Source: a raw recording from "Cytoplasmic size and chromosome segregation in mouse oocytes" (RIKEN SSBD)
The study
The authors artificially decrease or increase the cytoplasm of mouse oocytes, film them and controls through meiosis I, and ask whether cytoplasmic size affects the acentrosomal spindle (one without centrosomes) and chromosome segregation.

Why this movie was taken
It is one of many raw recordings made to compare oocytes with different cytoplasmic volumes. Whether this one is halved, doubled or a control was not recorded. Left panel: confocal fluorescence, a maximum projection of 11 planes 4 µm apart. Green (EGFP) is probably spindle microtubules and magenta (mCherry) probably chromosomes; both are inferred, as the archive names no markers. Right panel: transmitted light, middle plane only, so it may not show everything in the projection. The field is 53 µm wide. There are 200 frames, about 4.87 min apart, from 0 to 968.7 min; 12 are missing and black. The stage at the first frame is not recorded. Whole-field jumps are probably the microscope re-centring. Images are smoothed, with fixed contrast per channel and uncorrected bleaching. The movie was not chosen for what it shows and may be uneventful.

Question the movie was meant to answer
How do the green and magenta signals change in arrangement and position over the recording, and when?

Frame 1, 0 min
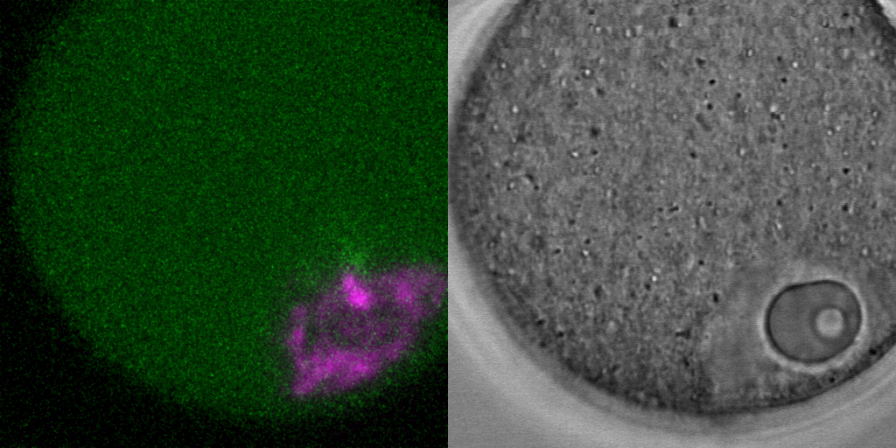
This is a mouse oocyte at the start of meiosis I. It normally rests in prophase with its chromosomes inside a large nucleus, the germinal vesicle. On resumption, the envelope breaks down and, without centrosomes, many microtubule-organizing centres and microtubules nucleated near the chromosomes build a spindle. The spindle usually becomes bipolar, aligns the bivalents, moves to the cortex and sends one set of homologs into a small polar body. The study asks whether cytoplasmic volume, which sets the supply and dilution of spindle and checkpoint components, affects this.

The oocyte is still at the germinal vesicle stage, or only just leaving it, because its round nucleolus persists within a smooth, granule-free nuclear area. The nucleus is clearly off-centre: its chromatin is centred only about 8 µm from the cortex in a cell about 60 µm wide. The probable chromatin marker spreads around the nucleolus in uneven clumps with an angular outline, so individual condensed bivalents cannot be seen; that outline belongs to the chromatin, and the envelope itself is not sharp here. No spindle exists: the presumed microtubule marker is diffuse in the cytoplasm and weaker over the nucleus, except for a faint focus beside the brightest chromatin clump, possibly an organizing centre at the nuclear surface. The cell is smaller than typical full-grown oocytes, which would fit reduced cytoplasm but does not prove it.

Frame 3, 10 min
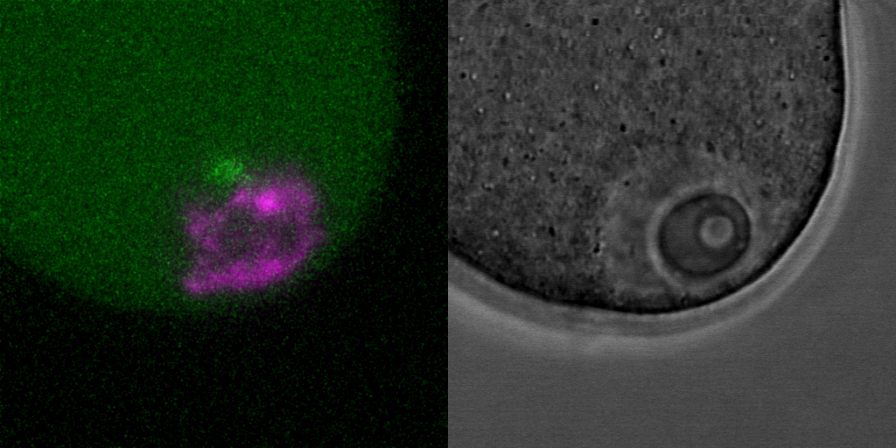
The oocyte is still before any visible spindle assembly, but it seems to be strengthening a microtubule-organizing centre at the nuclear surface. The presumed microtubule focus, a faint haze at first, becomes a brighter, compact patch about 3-4 µm wide on the side of the nucleus facing the cell interior. In other mouse oocytes, such centres recruit pericentriolar material and nucleate more microtubules as meiosis resumes. Projection cannot show whether this one touches the envelope.

The nucleolus persists, and the presumed microtubule marker remains depleted across much of the nuclear area, so there is no clear sign of envelope breakdown. The chromatin-filled region keeps its angular outline but shortens along its long axis, from about 20 to 17 µm, between 5 and 10 min. The nucleus may be deforming under cytoskeletal forces or turning, since the bright chromatin clumps also change arrangement; individual bivalents are still not resolved. It remains close to the cortex, so the apparent displacement is recentring.

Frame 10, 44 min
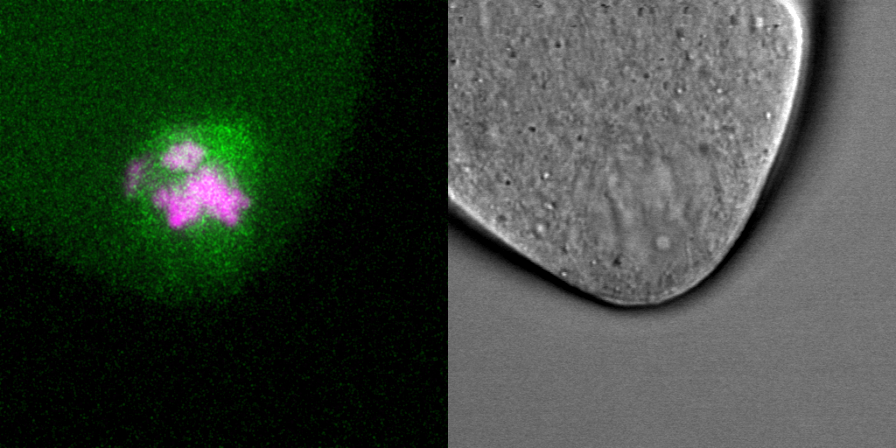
The oocyte has resumed meiosis: its germinal vesicle breaks down and spindle assembly begins. At 19 min the nucleus still has a clear outline and excludes the presumed microtubule marker. By 24 min its margin is ragged and the nucleolus has shrunk from about 10 to 8 µm; by 29 min the nucleolus is reduced to a small remnant and the marker has filled the nuclear area to cytoplasmic level. Breakdown therefore falls between 19 and 29 min.

The chromatin then condenses into bright clumps and gathers into one main mass with smaller outlying ones; bivalents remain unresolved. Up to 34 min the presumed microtubule signal stays mostly at its interior-facing focus. By 39-44 min it spreads into a cloud around the chromosomes, still strongest on that side and without poles. In other mouse oocytes, CDK1 activation and Ran-GTP around chromatin promote this nucleation.

The cortex beside the chromosomes flattens by 29 min, bulges out over them as a narrow lobe at 34-39 min and is a blunt cone by 44 min. Actomyosin contraction is one possible cause, but this is no polar body: chromosomes have not segregated. The chromosomes already lie slightly deeper at 44 min, about 12 µm from the cortex instead of 9, partly because the bulging cortex has changed shape around them.

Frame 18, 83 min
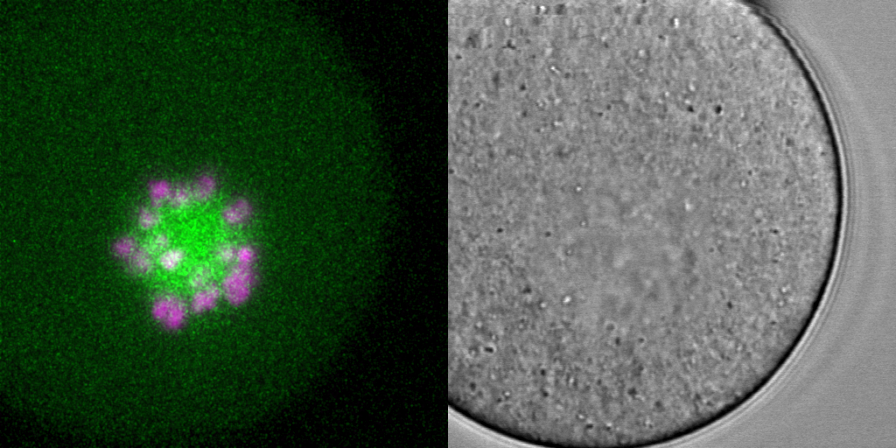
The oocyte has built a compact microtubule ball, moved its chromosomes to the outside of it and carried the whole assembly deep into the cytoplasm, an early prometaphase arrangement. At 49 min the presumed microtubules are still a loose cloud, with faint strands reaching toward the nearby cortex. By 58-63 min they concentrate between the outlying chromosomes and the main mass. By 73-78 min that mass has broken up, leaving separate bodies around a dense core about 13 µm wide. Between 78 and 83 min the pattern holds. Fewer than the expected 20 bivalents can be counted, so some overlap.

The chromosomes' centre lies about 15 µm from the nearest cortex at 49 min, 18 µm at 58 min and 20 µm at 78-83 min. The cortical bulge is gone by 49 min, so that deformation was transient and its relaxation explains only the first part of this. The cell section is then wide, about 57 µm, so the view does not suggest a cortical spindle seen from above. In other mouse oocytes, active actin-positive vesicles centre large objects during meiosis I as well as prophase (PMC7054987); that could act here.

In other mouse oocytes, kinesin motors and growing microtubules push chromosome arms outward before stable kinetochore attachments form; that probably explains the spread. A few bodies overlie the core, which fits a shell, but a belt seen along the spindle axis could look similar in projection. No poles are visible.

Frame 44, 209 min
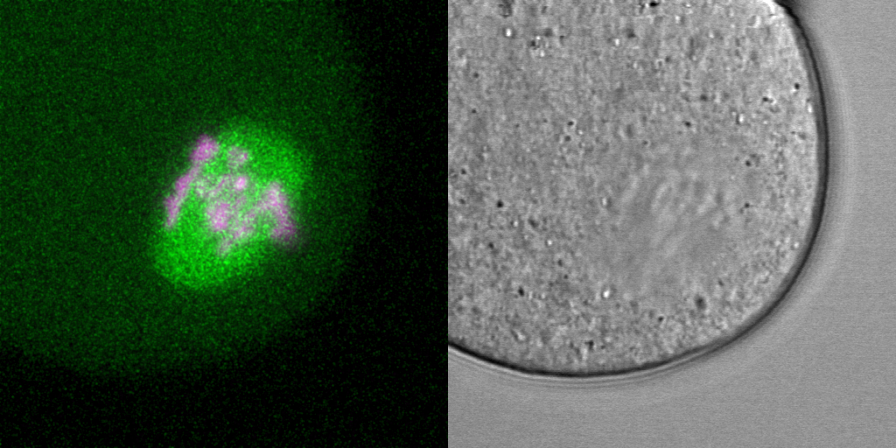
The oocyte converts its microtubule ball into a bipolar spindle, moves it out toward the cortex and begins drawing its chromosomes toward the equator. From 83 to 151 min the ball hardly grows, staying 13-14 µm across near the cell centre, with its chromosomes centred 20-23 µm from the cortex and spread around it as separate bodies. It then elongates quickly, to about 18 µm at 161 min and 23 µm at 175-185 min, before settling at about 21 µm. In other mouse oocytes, kinesin-5 sliding of antiparallel microtubules turns a spherical spindle into a bipolar one (PMC12457643). A spindle tilting into view could contribute, but at 166 min chromosomes still span most of the length, favouring the earlier shell over an end-on belt.

As the spindle elongates it also migrates: its chromosomes go from about 20 µm deep at 166 min to 17 µm at 190 min and 15 µm at 200-209 min, with the axis roughly parallel to the nearest cortex. In other mouse oocytes, formin-2-dependent actin drives migration from the centre to the cortex (PMC6959240); rolling of the cell could add to it in projection.

The chromosomes first lie toward one half of the spindle, leaving one end empty at 175-185 min, and are centred again by 195-200 min. At 209 min several are drawn out along the axis, matching parallel streaks in transmitted light, so bivalents are probably being stretched between opposite poles. The plate is still broad and uneven.

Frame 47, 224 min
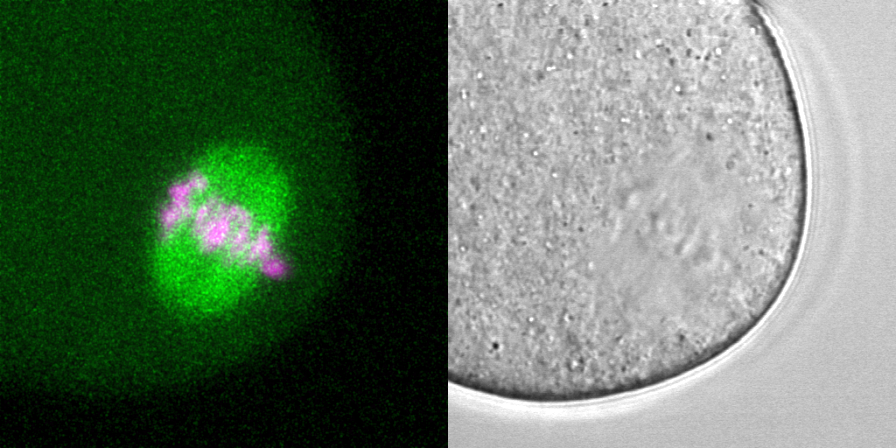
The oocyte is pulling its chromosomes toward the spindle equator, moving from broad prometaphase toward metaphase I. Chromosomes in the middle of the spindle were spread over roughly 10 µm of its axis at 209 min. They occupy about 8 µm by 214 min and form a band about 6.5-7 µm thick from 219 min; in transmitted light, short streaks now line up across the clear spindle area. The spindle does not lengthen, so the chromosomes are moving within it rather than being carried by its growth.

In other mouse oocytes, kinetochore motors, microtubule dynamics and chromokinesin pushing on the arms cooperate in this congression, while Aurora B/C corrects faulty attachments. Opposing kinetochore pulls probably balance here.

Alignment is not complete: chromosomes on the interior-facing flank still trail toward one pole, though that group shortens, and a compact body sits at the opposite edge of the plate. No homologs separate. The outward movement of the spindle slows: its chromosomes stay centred about 14-15 µm from the cortex.

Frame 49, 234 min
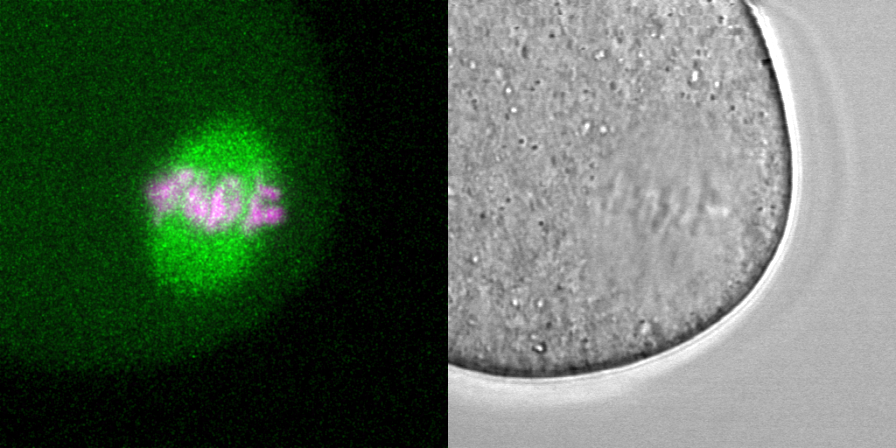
The oocyte is levelling its metaphase plate by bringing the edge chromosomes to the spindle equator. At 224 min the group on the interior-facing flank was displaced toward one pole and the compact body on the opposite flank toward the other, which made the plate oblique. Relative to the cell, they shift about 2-4 µm in opposite directions, mostly by 229 min for the compact body, so the plate now lies nearly at right angles to the spindle. The spindle outline turns much less than the plate, which favours chromosome movement within it, although rolling about its axis could add to the effect in projection.

At 234 min the compact body shows two linked lobes about 3 µm apart along the spindle axis. This may be one bivalent whose homologs have turned toward opposite poles, or two separate bivalents; its link to the plate gives no sign of anaphase.

Balanced kinetochore pulls probably maintain the band, still about 7 µm thick. The spindle stays about 20 µm long and does not migrate.

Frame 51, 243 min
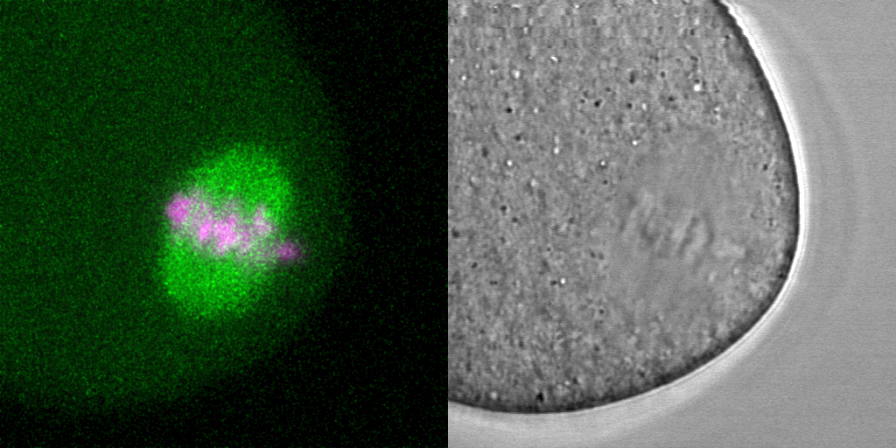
The oocyte is holding its chromosomes near the spindle equator, but the plate is still being rearranged at its edge. The spindle keeps its roughly 20 µm length and its orientation, while the plate turns by about 10° and now lies closer to perpendicular to the spindle axis, so the levelling described at 234 min was not finished.

The two-lobed body at the cortex-facing edge does not split into a separating pair. By 239 min one lobe is fainter and lies nearer the main plate, while the other protrudes outward. By 243 min a single, dimmer body sits at or just beyond the edge of the dense microtubules, joined to the plate by faint chromatin signal. This weakens the reading of one stably stretched bivalent. Two neighbouring bivalents moving independently, or one rotating, are both possible, since the coarse focal planes could hide or dim a lobe.

The plate remains about 6-7 µm thick. Probably attachments are still being adjusted; neither anaphase nor clear spindle migration is visible.

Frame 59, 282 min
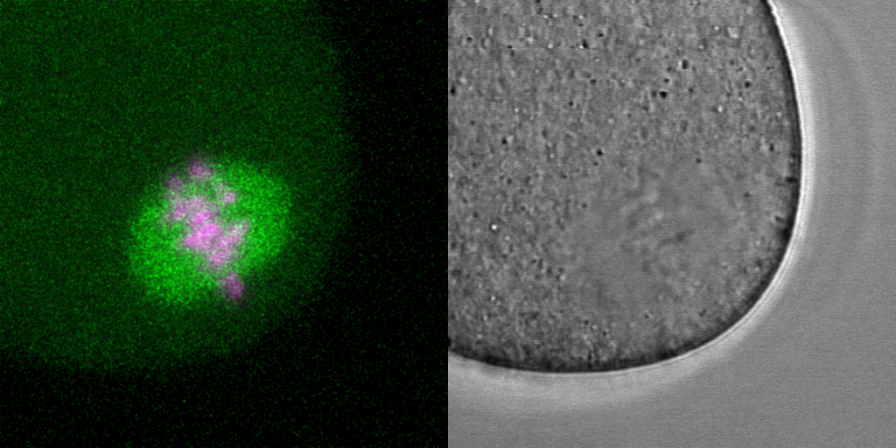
The oocyte's spindle turns while its metaphase plate stays intact. The axis drifts by about 15° up to 263 min and turns another 20° by 282 min, mostly in one step between 273 and 277 min. The plate swings the same way but further, by about 35-40° between 263 and 282 min, fastest in the last 5 min. It stays roughly perpendicular to a spindle still about 20 µm long, so bodily rotation probably explains much of the turn, while rearrangement of edge chromosomes explains the plate's extra swing. Actin-driven forces or cytoplasmic flow could turn the spindle, but so could rolling of the whole cell, since the cortical outline changes too. The spindle has not clearly come closer to the cortex.

The cortex-facing body briefly shows a second lobe toward one pole at 248 min, then is single from 258 min, still next to the plate. That fits a bivalent changing orientation, although overlap remains possible. From 268 min, bodies also stand apart at the plate's opposite end, so alignment there is looser. About four hours after envelope breakdown, homologs show no coordinated separation.

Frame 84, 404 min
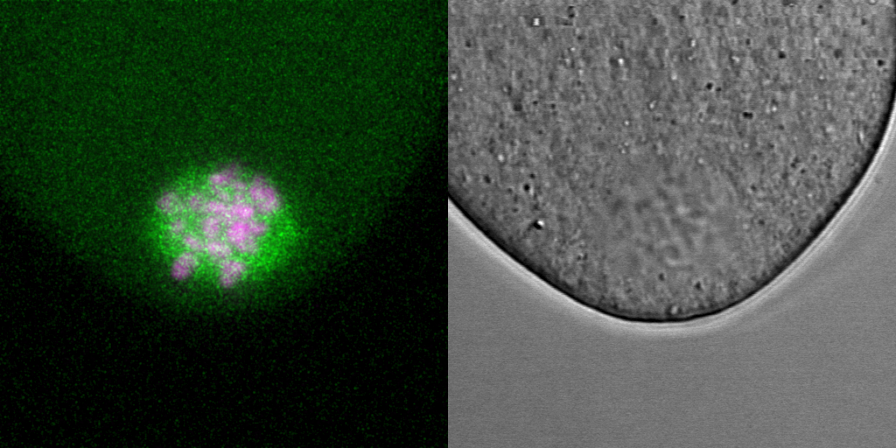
The oocyte still appears to be in metaphase I, about six hours after envelope breakdown, but its spindle keeps reorienting and finally tips toward the viewing axis. By 321-341 min one pole faces the nearby cortex, and parallel chromatin streaks at 321 min fit bivalents pulled toward opposite poles.

By 365 min the plate has opened into a roughly round field of separate bodies, 13-15 µm across, close to its earlier side-on width. The spindle outline meanwhile shortens from about 20 to 16 µm and transmitted light shows a mottled pattern instead of streaks, so this is probably a plate seen obliquely or nearly end-on. Real chromosome dispersal or spindle shortening could contribute, and this angle could hide separation along the axis.

The adjacent cortex becomes more conical by 404 min, through contractility or rolling of an asymmetric cell. No polar body is visible, and depth obscures whether the spindle has migrated.

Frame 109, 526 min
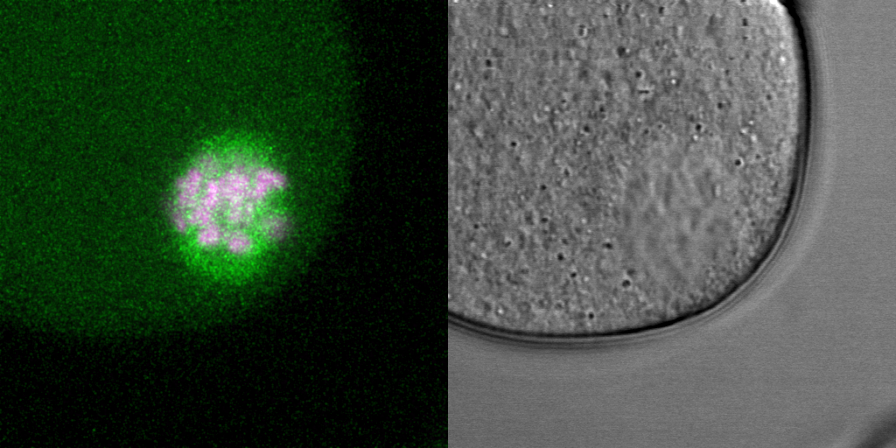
The oocyte remains in metaphase I, about eight hours after envelope breakdown, with a bipolar spindle that keeps changing its angle to the viewing axis. At 424-443 min nearly 20 chromosome bodies form a round field, consistent with a plate of mostly intact bivalents seen end-on. By 487 min two broad, largely chromosome-free ends flank a wide band, and the spindle again measures about 22 µm. This supports tilt rather than lasting shortening or dispersal, and argues that no homolog separation was hidden by the earlier angle.

The axis swings by 506 min, then appears oblique again at 526 min, about 18 µm long. The cortex changes from conical to rounded over the same period, so the whole cell probably rolls, although actin-driven spindle turning could contribute.

Some chromosomes lie at or beyond the plate's microtubule-rich edge, including one set apart at 487 min, so the plate is still loose. Whether imperfect attachments are keeping the spindle checkpoint active is unknown. No polar body forms, and there is no clear migration.

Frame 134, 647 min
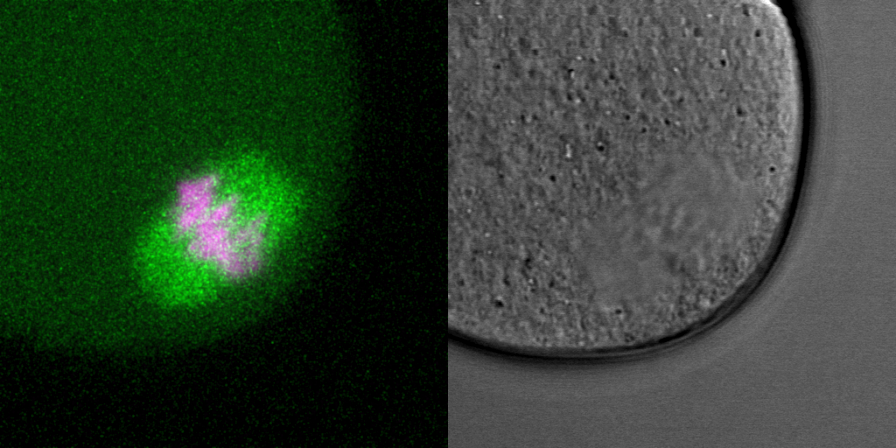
The oocyte still holds its homologs together in metaphase I, more than ten hours after envelope breakdown. Its spindle comes back to a nearly side-on view by 545 min, at 21-22 µm long, supporting tilt as the cause of the earlier round chromosome field. The axis then turns by about 30° within 5 min, rocks back and forth by 10-20°, and ends roughly 55° from where it was at 545 min; the plate follows by about 40°, so the spindle is rotating or the cell is rolling. A brief shortening and broadening of the plate at 608 min again fits tilt.

The body set apart toward one pole at 545 min is gone from that place by 560 min. A body instead protrudes from the cortex-facing edge, and a pointed projection remains there until about 589 min; this may be the same bivalent joining the plate edge, or a neighbour. Chromatin projections toward one pole suggest bivalents under tension, but the plate remains uneven.

By 647 min the spindle lies roughly parallel to the nearby cortex, without a polar body. Many mouse oocytes would have entered anaphase by now; checkpoint activity, imaging stress or poor maturation could explain this delay, and the movie cannot distinguish them.

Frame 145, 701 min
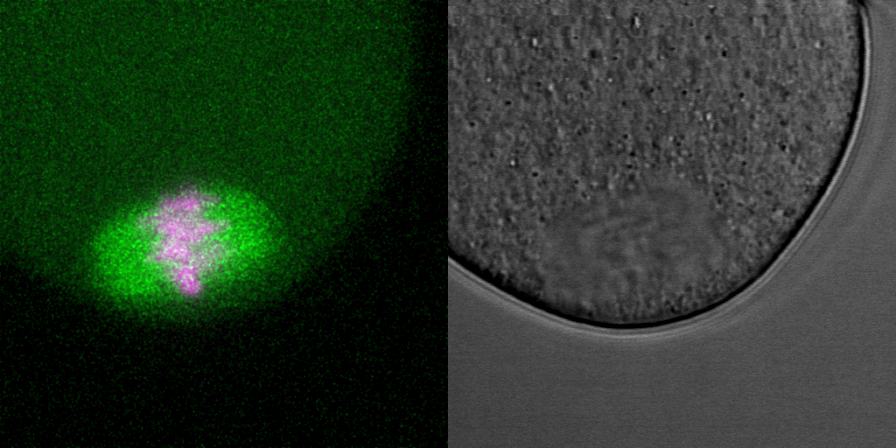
The oocyte remains in metaphase I, more than eleven hours after envelope breakdown, with its homologs still held together. The spindle stays about 21-22 µm long and the plate about 7 µm thick. Its axis swings about 40° one way until about 672 min, reverses most of that by 681-696 min, then starts back by 701 min. Since the plate largely turns with it, this looks like rocking of the spindle or whole cell rather than progress toward anaphase.

The plate comes slightly nearer the surface, its centre shifting from about 11 to 10 µm and its cortex-facing end from about 5 to 4 µm in projection by 652-657 min, and mostly stays there. The cortex also becomes more conical, so rolling of an asymmetric cell could explain this small change as well as actin-driven approach.

Chromatin projections point toward the poles along both plate faces, probably bivalents stretched by kinetochore pulls. A compact body protrudes from the cortex-facing end, most clearly from 667 min, so the plate is still uneven. Whether faulty attachments maintain the arrest remains unknown.

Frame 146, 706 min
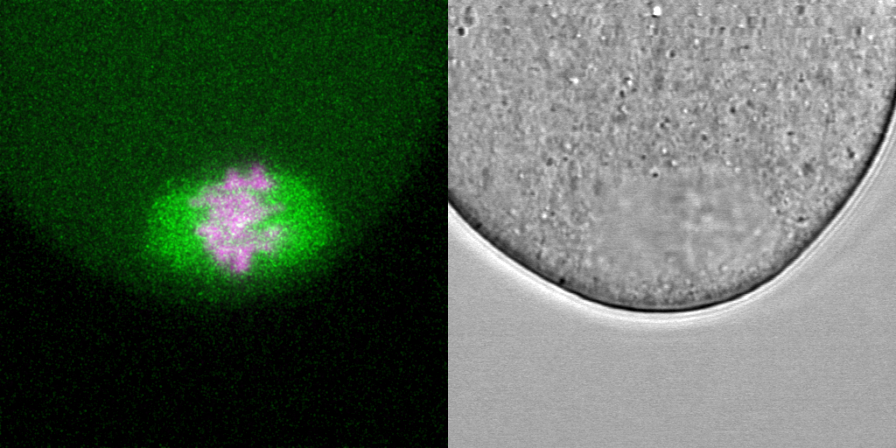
The oocyte is still in metaphase I, and spindle and cell appear to be turning together. The spindle axis continues the swing that restarted before 701 min, turning by another 10° or so, and the plate turns the same way by roughly 10-15°. The cortical flanks tilt in that direction too, by a smaller amount, which favours rolling of an asymmetric cell for at least part of the swing. Most of the apparent displacement is recentring: the plate still ends about 4 µm from the cortex, so there is no clear migration.

The plate is somewhat broader and less deeply notched, and the compact body that protruded at its cortex-facing end no longer stands apart. That bivalent may have moved into the plate, but a changed viewing angle could merge it with its neighbours; the less distinct streaks in transmitted light fit such a tilt. Chromatin still projects poleward, and small bodies now stand out at the interior-facing end. The spindle remains about 22 µm long and no gap splits the plate, so this broadening is not evidence of anaphase.

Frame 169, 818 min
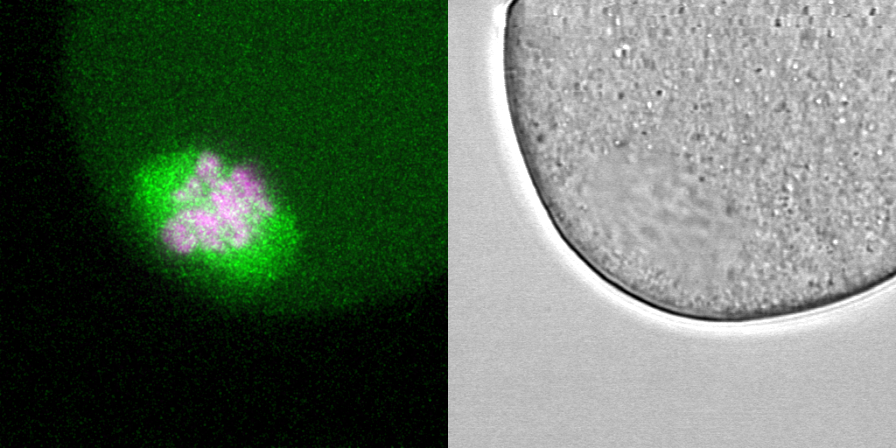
The oocyte is still in metaphase I about 13 hours after envelope breakdown, and the reversing turns of its spindle look partly like rolling of the whole cell. The spindle axis swings about 20° one way by 745 min, then some 55° back, well past its starting angle, by 818 min. The cone-shaped cortex swings in the same sense each time, and the plate stays a few micrometres from it, so there is no clear migration.

From 725 to 759 min the plate is mostly compact, about 6-8 µm thick, and streaks along the spindle axis at 759 min fit bivalents under tension. Bodies stand out at its interior-facing end at 759 min and at both ends at 779 min, so edge alignment remains unstable.

At 803-808 min the spindle outline shortens to about 19 µm and the chromosomes open into a round field of separate bodies about 12 µm across, as expected when the spindle tips toward the viewing axis. By 818 min the spindle again measures about 21 µm and the plate is about 9 µm thick, with gaps between its bodies. That looseness is probably the end of the same tilt, although some real loosening is possible. Two distinct homolog sets and a polar body are absent.

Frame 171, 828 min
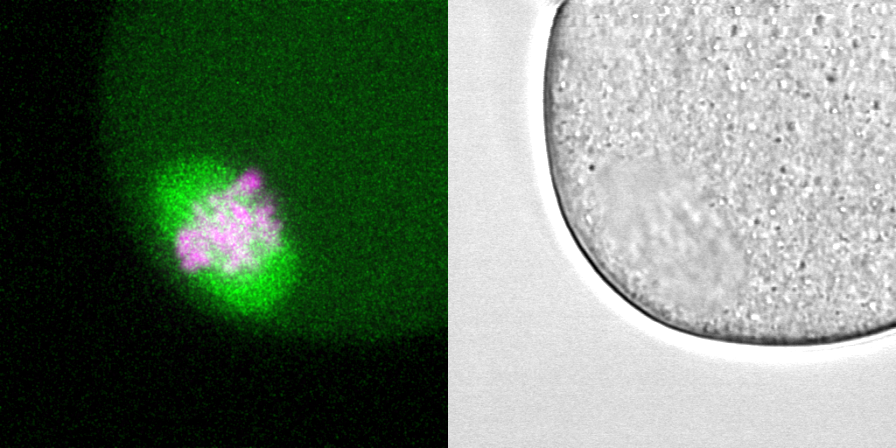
The oocyte is still in metaphase I, and its bivalents regroup within the plate without splitting into two sets. At 823 min a gap lies between a loose band reaching inward from the cortex-facing end and the bodies nearer the interior. That gap runs obliquely rather than straight across the spindle, and by 828 min chromatin largely fills it. The possible loosening raised at 818 min therefore does not develop into separation.

The plate remains about 8-9 µm thick and the spindle about 21 µm long. The axis turns about 20° further in the same direction as the swing before 818 min, nearly all of it in the last 5 min, and transmitted-light streaks become mottled, so tilt, and perhaps cell rolling, probably explain part of the plate's broad look.

A single body now protrudes at the interior-facing end, where two stood before, while the cortex-facing body merges into a wider clump. Edge bivalents are probably still reorienting, though overlap could contribute. No polar body forms.

